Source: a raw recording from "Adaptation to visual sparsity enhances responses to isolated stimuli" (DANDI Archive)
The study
The authors image genetically targeted neurons of the motion-vision pathways in the optic lobe of living, head-fixed flies by two-photon microscopy while light and dark patterns are shown. They ask how ON (brightening) and OFF (darkening) pathway neurons adapt to whether contrast changes are rare and isolated (sparse) or dense.

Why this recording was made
It is one of many, not chosen for what it shows, and may be uneventful. Mi1 neurons, ON-pathway medulla cells, express the calcium sensor GCaMP6f (driver R19F01; brighter = more calcium) in a female aged 2-7 days. One plane. Top: fluorescence. Bottom: difference from each pixel's median in the clip (grey none, white brighter, black dimmer). First minute of 10 min, 0 to 59.29 s, 168 frames, each averaging 3 raw frames; times are approximate, as the raw rate (8.45 frames/s) is inferred. Stimuli and their times are not recorded; scale unknown; view may be rotated or mirrored. Background was subtracted and images smoothed; alignment jumps were undone in 4 raw frames. Speckle is photon noise; paired black and white edges may be motion, faint stripes stray stimulus light, and whole-image jumps are not neural activity.

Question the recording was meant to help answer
How does calcium in Mi1 neurons change, if at all, during visual stimuli of differing sparsity?

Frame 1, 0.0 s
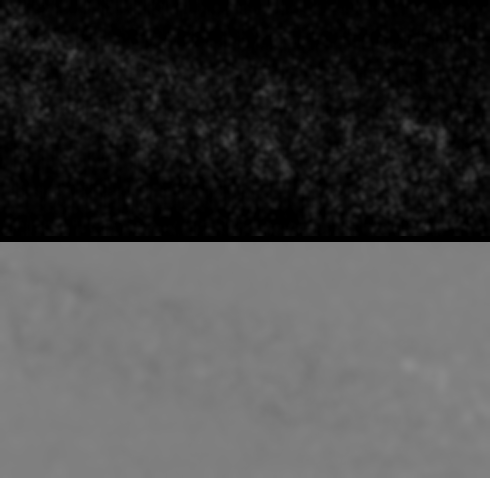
Mi1 neurons repeat across the medulla, one per visual column, so each samples roughly one point of the fly's view. From other work, photoreceptors drive the lamina cell L1, which depolarises to darkening and releases glutamate; this probably inhibits Mi1 through glutamate-gated chloride channels, so brightening relieves the inhibition. The inversion is not made at that synapse alone: Mi1 loses its light responses when the channel is missing everywhere but resists its loss in single cell types, and GABA receptors contribute (PMC6845231). Once depolarised, Mi1 admits calcium and excites T4, the first direction-selective ON cell, with acetylcholine. GCaMP6f reports that calcium, lagging voltage by tens to hundreds of milliseconds. The experiment asks whether this response gain depends on how often contrast changes arrive, and calcium here could reveal adaptation in Mi1 or inherited from its inputs.

At this moment the Mi1 population appears to be near its resting calcium level. A faint, patchy band of Mi1 processes crosses the plane, probably arbors in a medulla layer, though individual columns and layers cannot be assigned. Most of the band lies close to its median for the clip; a small patch toward one end is slightly above it, and a few others slightly below. These differences are weak enough to be photon noise, small shifts or modest local activity, so one frame shows no clear visual response.

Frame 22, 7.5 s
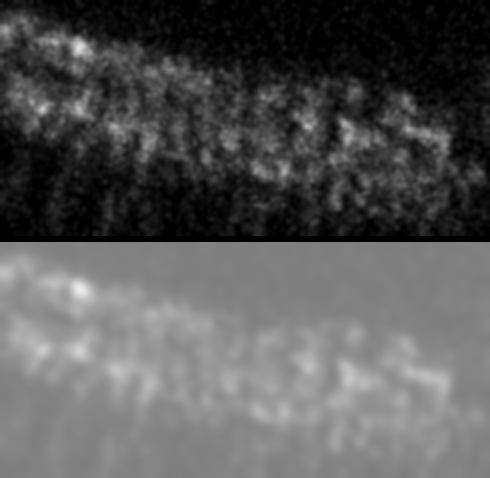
The Mi1 population has responded three times with brief calcium rises, peaking near 3.5, 5.3 and now 7.5 s, so about 2 s apart. Each time GCaMP6f brightens along almost the whole band within one or two samples (0.36 s each), with no order from one end to the other, while the tissue around it stays dark. Calcium therefore rises inside the processes; stray light or a shift would not give this pattern. Such regular, shared activity probably reflects repeated full-field brightening that reduces L1's glutamate release and lets Mi1 depolarise. A private internal rhythm is unlikely, since Mi1 in another fly of the same study pulses at the same spacing and nearly the same times. After each of the first two peaks calcium is back near baseline within about 1 s, as expected of a transient input, with calcium pumped out and the sensor unbinding quickly.

The responses are not identical: patches at one end are stronger now than at 3.5 s, while the opposite tip is weaker. Columns may differ in input or in where a sample falls on the peak, so this cannot show adaptation. Faint strands beyond the band, probably Mi1 neurites, also brighten. The quiet opening frame now fits a resting baseline.

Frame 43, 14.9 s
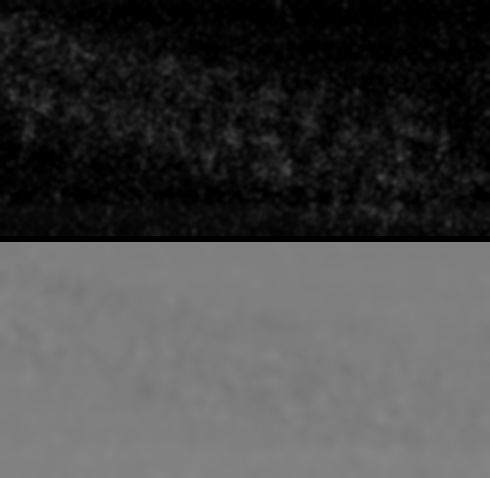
Mi1 cells keep responding together at a steady rhythm, as expected if full-field brightening releases them from L1's inhibition every 2 s or so. After 7.5 s, calcium peaks along the band near 9.6, 11.4 and 13.5 s, returns close to baseline within about 1 s each time, and is low again now between pulses. The fall roughly halves the signal every 0.36 s, which sets how fast calcium clearance and GCaMP6f together can report an ending input.

The columns rise almost together but do not fall alike: at 11.7 s both ends are still bright while the middle has dimmed, and at 13.8 s one end again outlasts the middle. Columns probably differ in local contrast or clearance rather than taking part in a travelling wave, though the scan also reaches different parts of the array at slightly different moments.

Peak heights vary a little without declining over the six pulses so far, which argues against lasting run-down; samples this coarse can clip a peak, so modest gain adaptation stays possible. Mi1 need not spike to do this: in other work it responds to light with graded depolarisation (PMC6823504). The slight dips below median now could be renewed inhibition or noise.

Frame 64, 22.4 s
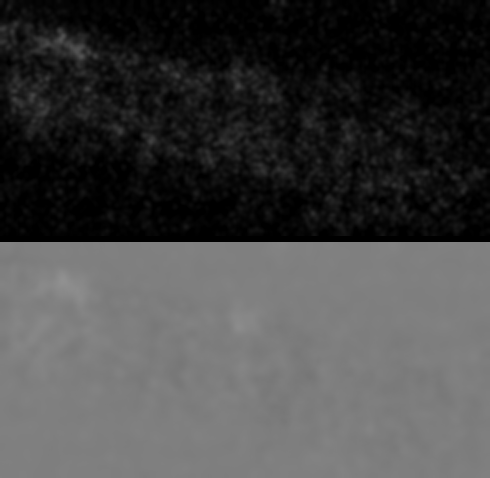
Mi1 cells end their run of shared pulses and then show only weak local activity. A seventh array-wide rise begins at 15.3 s, peaks at 15.6 s at about the same height as the earlier ones, and is gone by 16.7 s. The next pulse, due near 17.6 s, does not come, so the repeated brightening probably stopped. The array then stays near rest, apart from a hint of signal mid-array around 19 s, until about 21 s, when processes at one end brighten, mainly along one margin of the band, while most of the array stays near its median. That patch is still raised but weaker now, and a small mid-band patch on the same margin, barely visible at 21.3 s, is clearer.

These local signals are far weaker than the pulses. Probably only a few columns are being released from L1's inhibition, as local brightening in the fly's view would cause. One margin may stand out because it holds the terminals of a particular layer, or because the plane cuts the columns obliquely. The lingering signal could be sustained drive or repeated weak brightening. A slight displacement of the end patch may be tissue motion. Seven pulses of similar size show no obvious fatigue at this rate.

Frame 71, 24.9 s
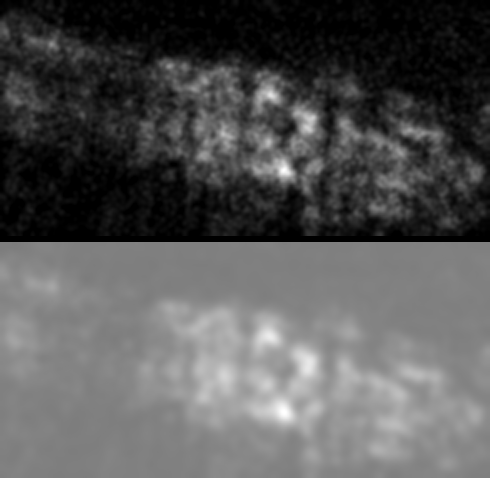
Mi1 cells are now being activated in sequence across the array, probably as a bright edge sweeps the fly's view and releases neighbouring columns from L1's inhibition in turn. The local signals seen at 22.4 s have faded by 23.1 s, and the band is near its median at 23.4 s. By 24.1 s calcium is high in the end opposite the earlier patch, by 24.5 s it has spread to mid-band, and now the middle is strongest while the first end is declining. The discrete bright clumps stay in place as their intensities change, so calcium rises in successive processes rather than tissue moving.

Mi1 cells need not pass this activity to one another: retinotopic input timing is enough, though a patchy stimulus switching on at different times could look similar. The far end also rises weakly, across a still-dim gap, suggesting separate input there. This is a different kind of response from the earlier pulses, which rose along the whole array within a sample or two, whereas here the middle lags the leading end by about half a second. The strongest columns now reach about twice their pulse height. A strong response after a lull fits an effect of sparsity, but does not demonstrate one, because the pattern itself has changed.

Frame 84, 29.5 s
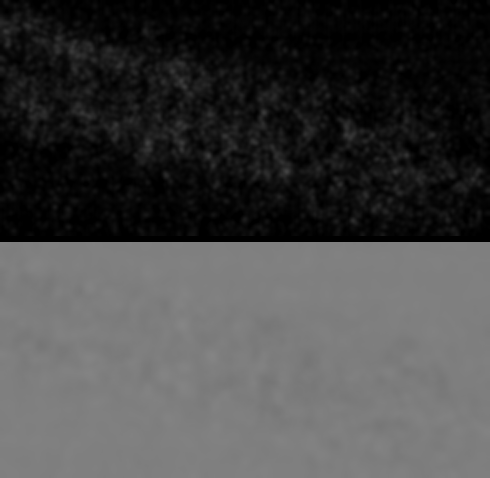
Mi1 cells are back at resting calcium after a second, stronger wave crossed the array in the same direction as the first. At 25.6 s the first response has partly faded in the end that led it and part of the middle. Calcium then rises in patches toward the far end at 25.9 s, and the wave follows: the leading end is strongest at 26.3 s, the middle near it at 26.6 s, the middle nearer the far end at 27.0 s, and columns close to the far end at 27.3 s. A bright feature crossing the fly's view in about 1 s, lifting L1's inhibition column by column, would give this order. The patches ahead of it, including the outermost far-end columns at 26.6 s, mean one edge is not enough; a second feature or a patterned scene is probably present. Small tissue shifts near 25.6 to 26.6 s are too slight to produce the march.

At 27.0 s regularly spaced clumps form two tiers, and thin strands light up beyond one margin. These probably mark column-by-column arbors in two layers and the axons leaving them; Mi1 is known to arborise in M1, M5 and M9-10, but which are cut here is unclear.

Most of the signal is gone by 28.0 s, lingering at the far end, and the array is quiet by 29.1 s. Many columns reach two to four times their height in the earlier shared pulses, so those pulses were not near the ceiling, though unknown contrast leaves gain untested.

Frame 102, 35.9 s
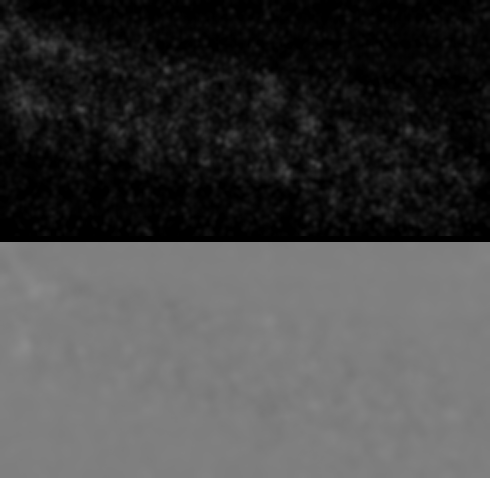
A small group of mid-array Mi1 columns holds calcium high for seconds while most of the array stays near rest, probably because a local part of the fly's view keeps them released from L1's inhibition. The array is still quiet at 30.5 s, these columns begin to rise at 31.6 s, and discrete clumps stand out at 32.7, 33.7 and 34.8 s. By 35.9 s they are almost back to baseline. That fall within about 1.1 s makes slow calcium clearance a poor explanation for the plateau; maintained drive or repeated brightening between samples fits better.

Two neighbouring clumps near one margin rise with one near the other, joined by a weaker fourth at 34.8 s. This supports the two-tier reading: probably two adjacent Mi1 columns, each with arbors in two layers sharing one input.

One end also rises weakly from 32.7 s, leaving a faint trace now. The steady clumps show no obvious run-down, but without the stimulus record this cannot test adaptation.

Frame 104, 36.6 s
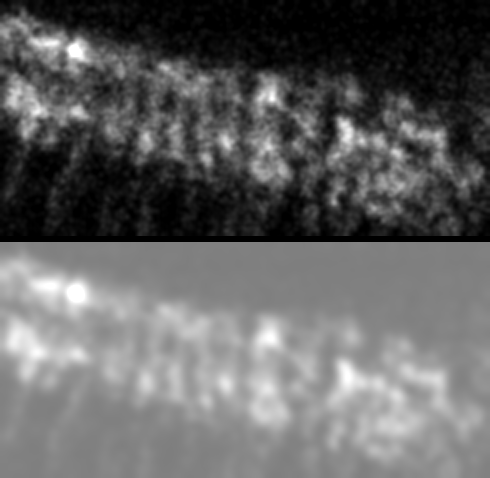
Mi1 cells across nearly the whole array go from rest to high calcium within about 0.7 s, probably because a widespread brightening lifts L1's inhibition from most columns. The rise is staggered: at 36.2 s the end opposite the one with the lingering trace, along with some mid-array clumps, is clearly raised while the trace end has barely begun. By 36.6 s the trace end has overtaken it and holds the brightest spot. A fast-moving bright edge would do this, as would a patterned onset or differing response latencies; three time points cannot separate them, and frame averaging blurs the onset.

Thin vertical processes now join the two tiers through mid-array, and strands continue beyond one margin. This strengthens the two-layer reading: calcium rises along the neurites linking one column's arbors, as well as in the arbors themselves.

Mid-array columns that were active moments ago respond again, so they are not refractory, but their gain remains untested.

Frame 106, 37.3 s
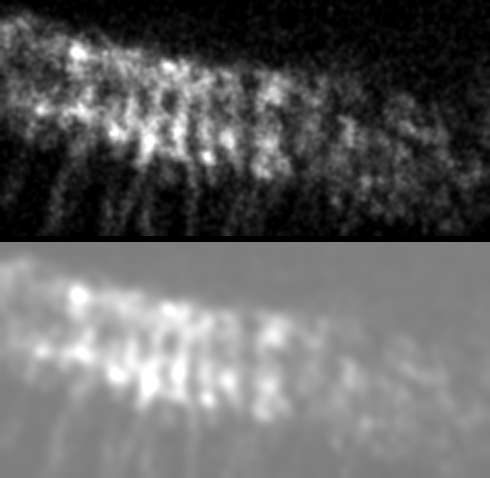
Mi1 activity is moving from the two ends into columns between them, so the nearly array-wide response at 36.6 s now looks like only part of a changing pattern. At 36.9 s the trace end is still strong while the opposite end has begun to fade. By 37.3 s that opposite end has lost much of its signal and the outermost processes of the trace end are declining, while neighbouring columns toward the middle rise sharply, mostly within the last 0.4 s. These columns were already moderately raised, so they probably received a second or stronger release from L1's inhibition, as when a bright feature moves across retinotopic inputs. A patterned stimulus that changes in place could do the same.

Both tiers and their connecting neurites brighten together, and strands beneath these columns become clearer as the outermost strand fades. That match supports the strands being axons of the same Mi1 cells, probably carrying the signal toward deeper medulla layers.

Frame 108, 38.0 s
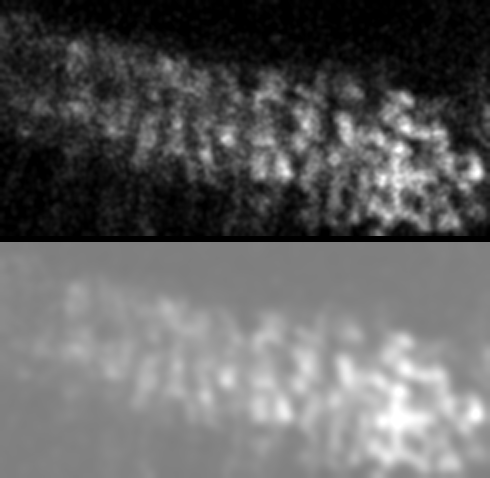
Mi1 calcium now sweeps the rest of the array in order, from the trace end through the middle to the opposite end, probably as a bright feature crosses the fly's view and lifts L1's inhibition column by column. At 37.6 s the trace half is already fading while mid-array columns peak and the near part of the opposite end rises. By 38.0 s that end dominates, including outermost processes that were still dim 0.4 s before, and calcium grades down behind it. The strands follow: they are clearest under mid-array at 37.6 s and mostly gone now.

This directed progression favours motion over an in-place pattern change, although a sequenced pattern could mimic it. The opposite end responds strongly for a second time within about 2 s, so successive bright features, such as bars of a moving grating, would explain why both ends were active at 36.6 s. Its arbors form a mesh rather than two tiers, probably because the plane cuts those columns obliquely.

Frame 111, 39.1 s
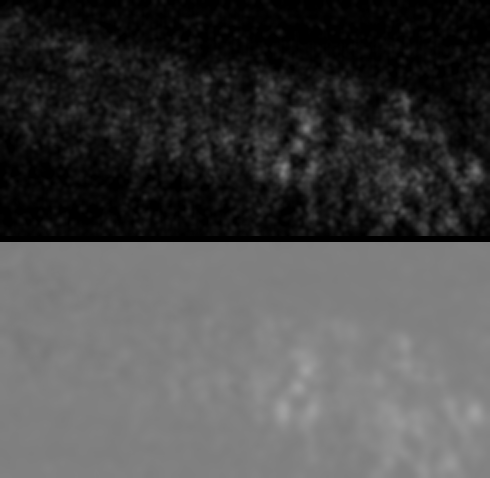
Mi1 cells are returning toward rest, with no further wave entering the array. Calcium drops across all columns by 38.3 s, although the end reached last is still strongest. The trace end is near its median by 38.7 s, and only faint signal remains in the other end now. Renewed L1 inhibition or simply the end of the brightening would both let calcium be cleared; GCaMP6f's own decay probably shapes part of this sub-second fall.

A few mid-array columns buck the trend: at 38.7 s they hold or slightly regain signal while neighbours fade, and they still stand out now in both tiers. Their arrangement resembles the group that stayed active from 31.6 to 34.8 s, so they may again receive local drive, or keep more calcium. Slight tissue motion at 38.3 s makes a true rebound uncertain.

My moving-grating idea weakens: a steady grating repeating every 2 s or so should have reactivated the trace end by now. A brief or changing pattern fits better.

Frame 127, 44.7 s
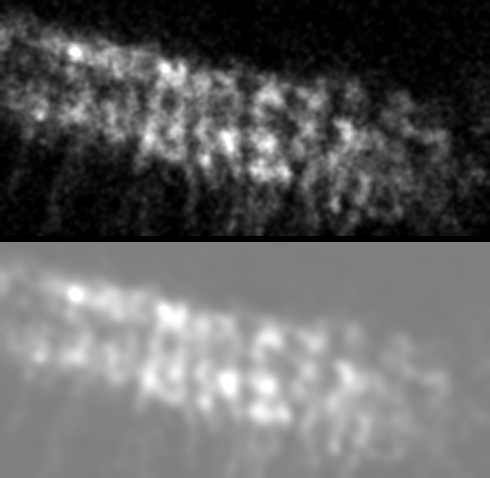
Mi1 cells rest for about three seconds, then a new response starts near the trace end and spreads into the middle, probably because a bright feature is again lifting L1's inhibition column by column. First the active mid-array group falls to baseline by 40.1 s, so its drive or calcium retention was short-lived. The mesh-like end reached last by the sweep is different: its calcium stops falling and rises slightly again at 39.4 to 39.8 s while the rest of the array goes quiet, so those columns probably receive a further weak brightening before fading.

The array is near its median from 40.8 to 43.7 s. After a faint stir mid-array at 44.0 s, calcium climbs steeply at 44.4 s, most in the columns near the trace end and moderately in the middle and the inner edge of the mesh. By 44.7 s the middle has overtaken the trace end, while the outer mesh is only weakly raised.

Both tiers, their connecting neurites and strands beyond the lower tier light up together. That layout would fit arbors in M1 and M5 with axons continuing toward M9-10, although the layers remain unconfirmed.

The quiet gap further weakens a continuous grating. The strong response shows that Mi1 stays responsive after the lull, but unknown contrast prevents judging whether gain recovered.

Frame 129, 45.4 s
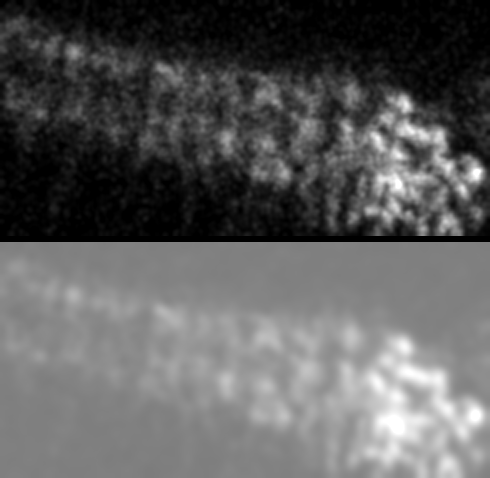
Mi1 activity now reaches the mesh-like end opposite the trace end, as the wave that began at 44.4 s completes its crossing, probably because a bright feature crosses the fly's view and lifts L1's inhibition from successive columns. By 45.1 s the trace end has lost much of its calcium and mid-array columns are starting to decline, while the inner part of the mesh end rises sharply. By 45.4 s the mesh end dominates out to its outermost clump, its innermost columns are already fading, and the strands beneath mid-array have nearly gone.

The crossing takes about 0.9 s from trace end to outer mesh, and its order and pace resemble the sweep ending at 38.0 s, so a moving or sequenced pattern explains it better than one widespread brightening. The mesh end's weak signal at 44.7 s reflected later rather than weaker drive. A fixed lag there is unlikely, since this end led the trace end at 36.2 s. Its strong repeat response shows no obvious fatigue, but gain remains untested.

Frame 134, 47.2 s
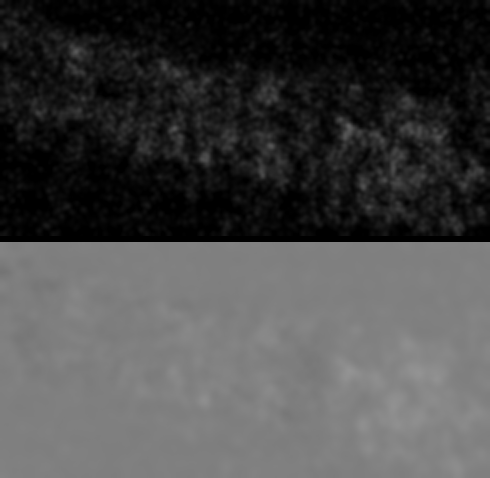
Mi1 cells give a second, patterned response before settling to rest, probably because brightening at several separate places again relieves L1's inhibition of particular columns. The mesh end loses much of its calcium by 45.8 s. By 46.2 s two groups of mid-array columns and the inner mesh have risen again, while columns in the gap between them stay dim and the outermost mesh clump and trace end keep fading. These groups hold their positions through 46.5 s, fade together by 46.9 s, and are nearly at baseline now, so this phase looks like a pattern appearing in place rather than another sweep.

Both tiers, their vertical neurites and faint strands below share the mid-array rise. Tissue motion may contribute, but the opposing changes make a focus shift alone unlikely. Mid-array activity also outlasted the sweep that ended at 38.0 s, so a repeated stimulus sequence is possible. The weaker mesh rebound could reflect adaptation, lower contrast or partial stimulation; these cannot be separated.

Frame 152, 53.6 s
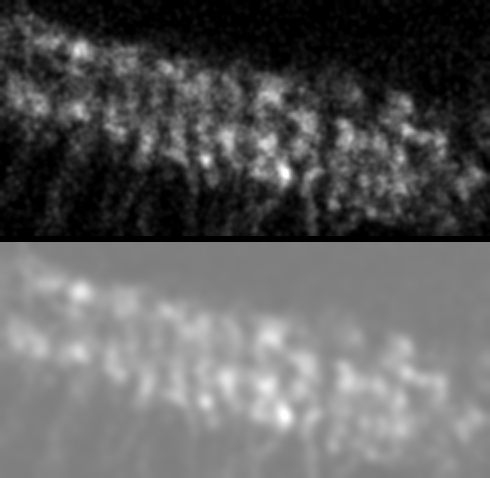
Mi1 cells rest for over four seconds, then a wave of calcium fills the array from the mesh end to the trace end, probably as a bright edge or spreading pattern lifts L1's inhibition from successive columns. The mesh end's residual signal is gone by 48.3 s, and the array stays close to its median through 52.5 s, with no gradual build-up. At 52.9 s the mesh and the middle next to it are already raised while the trace end is at rest; by 53.2 s the front has passed mid-array; and by 53.6 s it has reached the trace end, so both ends and the middle are high together. Crossing takes about 0.8 s.

Unlike the sweeps ending at 38.0 and 45.4 s, this one runs away from the mesh, and columns stay raised behind the front, so the array fills rather than passing a narrow band along. An edge that leaves brightness behind it would fit, as would a pattern appearing in sequence. At 53.6 s a few mid-array clumps of the lower tier and the trace end are strongest, and strands below many columns also brighten, which fits Mi1 axons sharing the signal with the arbors in both tiers.

Response series beginning near 24, 36, 44 and 53 s, separated by mostly quiet gaps, hint at repeated stimulus epochs. The strong response after silence would suit recovered gain, but contrast or extent of stimulation could equally produce it.

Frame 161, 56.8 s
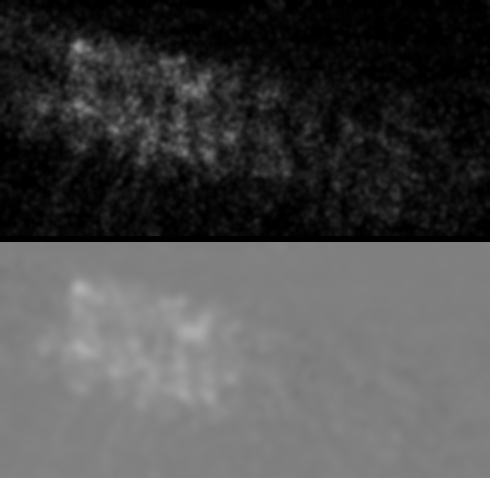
Mi1 cells now pass a second, stronger wave of calcium along the array from the mesh end toward the trace end, probably because another bright edge crosses the fly's view in the same direction as the one just before. The first response fades from the mesh and middle by 54.3 s; the outermost trace-end columns, reached last, peak at 54.0 s and keep some calcium until 55.4 s. At 54.7 s most other columns are near rest, but one or two beside the mesh and the outermost mesh clumps stand out, both tiers and a strand lighting together in the former, as expected of single Mi1 cells.

The mesh is strongest at 55.0 s. By 55.4 s the middle has overtaken it, up to an abrupt boundary, so input is spatially confined. That front crosses most of the trace half by 55.7 s, and columns nearer the trace end peak at 56.1 s while the mesh empties; only about a quarter of the peak remains in the trace half now.

This direction matches the wave at 26.3 to 27.3 s and opposes the sweeps ending at 38.0 and 45.4 s, so the stimulus probably moves both ways. Columns of the trace half reach about twice their level in the preceding wave, so fatigue is not evident. In other work a high-contrast surround suppresses Mi1's responses (PMC10256145), which could weaken responses to broad patterns.

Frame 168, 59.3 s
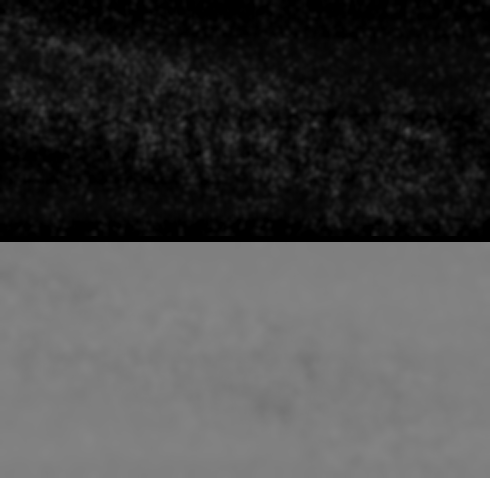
Mi1 cells in the trace half lose their calcium quickly and the whole array returns to rest, probably because L1's inhibition resumes or the brightening ends. At 56.8 s calcium there is still raised in both tiers and faintly in the strands below. It drops markedly by 57.2 s, is faint by 57.5 s and near the median by 58.2 s. The signal falls by about half every 0.36 s from its peak at 55.7 to 56.1 s, much like the decay after the early shared pulses, so calcium clearance and sensor unbinding after a single passing input are enough; no renewed drive is needed.

The fall is uneven. A column toward the outer end and an upper-tier clump nearer mid-array outlast their neighbours at 57.2 s, perhaps through stronger input or later release.

Slight dips below median afterwards could be renewed inhibition, noise or motion. The faint glow at 59.3 s extends outside the arbors, so it is probably stray light, not Mi1 calcium. Over this minute Mi1 remains responsive after both lulls and clustered activity, but sparsity-dependent gain cannot be judged without the stimulus record.

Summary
Mi1 neurons repeat column by column across the medulla. From other work, brightening reduces L1's glutamate release and frees Mi1 from inhibition, with GABA also involved (PMC6845231); Mi1 depolarises, calcium enters, and it excites T4. The recording starts near rest (0.0 s). Seven array-wide calcium pulses follow about 2 s apart (peaks near 3.5, 5.3, 7.5, 9.6, 11.4, 13.5 and 15.6 s), then the array is quiet apart from weak local signals. From 24 s come four series of larger, ordered responses. Two waves run from the mesh end toward the trace end, the first only to mid-array (24.1-24.9 and 26.3-27.3 s). A few mid-array columns stay active from 31.6 to 34.8 s. Nearly the whole array responds at 36.6 s, and activity then travels from the trace end to the mesh end by 38.0 s. A similar sweep runs at 44.4-45.4 s, with separate groups active at 46.2 s. Two more waves run from mesh to trace at 52.9-53.6 and 55.0-56.1 s. Single responses fade within one to two seconds, and the array is at rest by 58.2 s. Another fly's opening minute shows seven pulses and then waves in the same order at nearly the same times, so visual input, not private activity, probably sets these patterns, without Mi1 cells needing to pass activity to one another.

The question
Partly. Mi1 calcium clearly changes: it rises from baseline in arbors and neurites, locally or array-wide, and returns quickly (3.5-16.7, 36.2-39.1, 44.4-48.3 and 52.9-58.2 s). How it depends on sparsity is not answered. The seven pulses keep a similar height (no downward trend), and strong responses follow both quiet periods (36.6, 44.7, 53.2 s) and other responses closely (26.6, 45.4, 55.4 s), so there is no obvious lasting fatigue. Most columns reach about two to four times their pulse height in the strongest later waves, but those stimuli probably differ in contrast, extent and motion, so this is not a measure of gain. Coarse sampling also clips peaks, and modest adaptation remains possible. Quiet calcium does not prove a sparse stimulus. Without stimulus type, contrast and timing, response size cannot be converted into gain.

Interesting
1. Both tiers, their connecting neurites and the strands below often brighten together (37.3 s). Calcium may rise throughout a single Mi1 cell rather than only in terminals. Moderately sure of the shared rise, less of cell identity; label single Mi1 cells and compare timing by layer with faster imaging.

2. Certain mid-array columns outlast their neighbours (31.6-34.8, 38.7-39.1 s). They may receive local drive or clear calcium more slowly; the ordinary halving of their signal every 0.36 s after 34.8 s favours drive. The persistence is fairly clear, though motion affects 38.3 s. Map receptive fields, then give each column identical flashes and compare decay.

3. The array-wide pulses (3.5-15.6 s) are much smaller than the travelling waves (26.3-27.3, 55.0-56.1 s) in the same columns. A high-contrast surround suppresses Mi1 responses in other work (PMC10256145), and GABAergic C2 feedback limits Mi1's peak response to full-field flashes (PMC13211874), so broad brightening may recruit inhibition; lower contrast or shorter flashes could also explain it. Fairly sure of the size difference, low confidence in the cause; vary spot size at fixed contrast and duration, and repeat with C2 silenced.

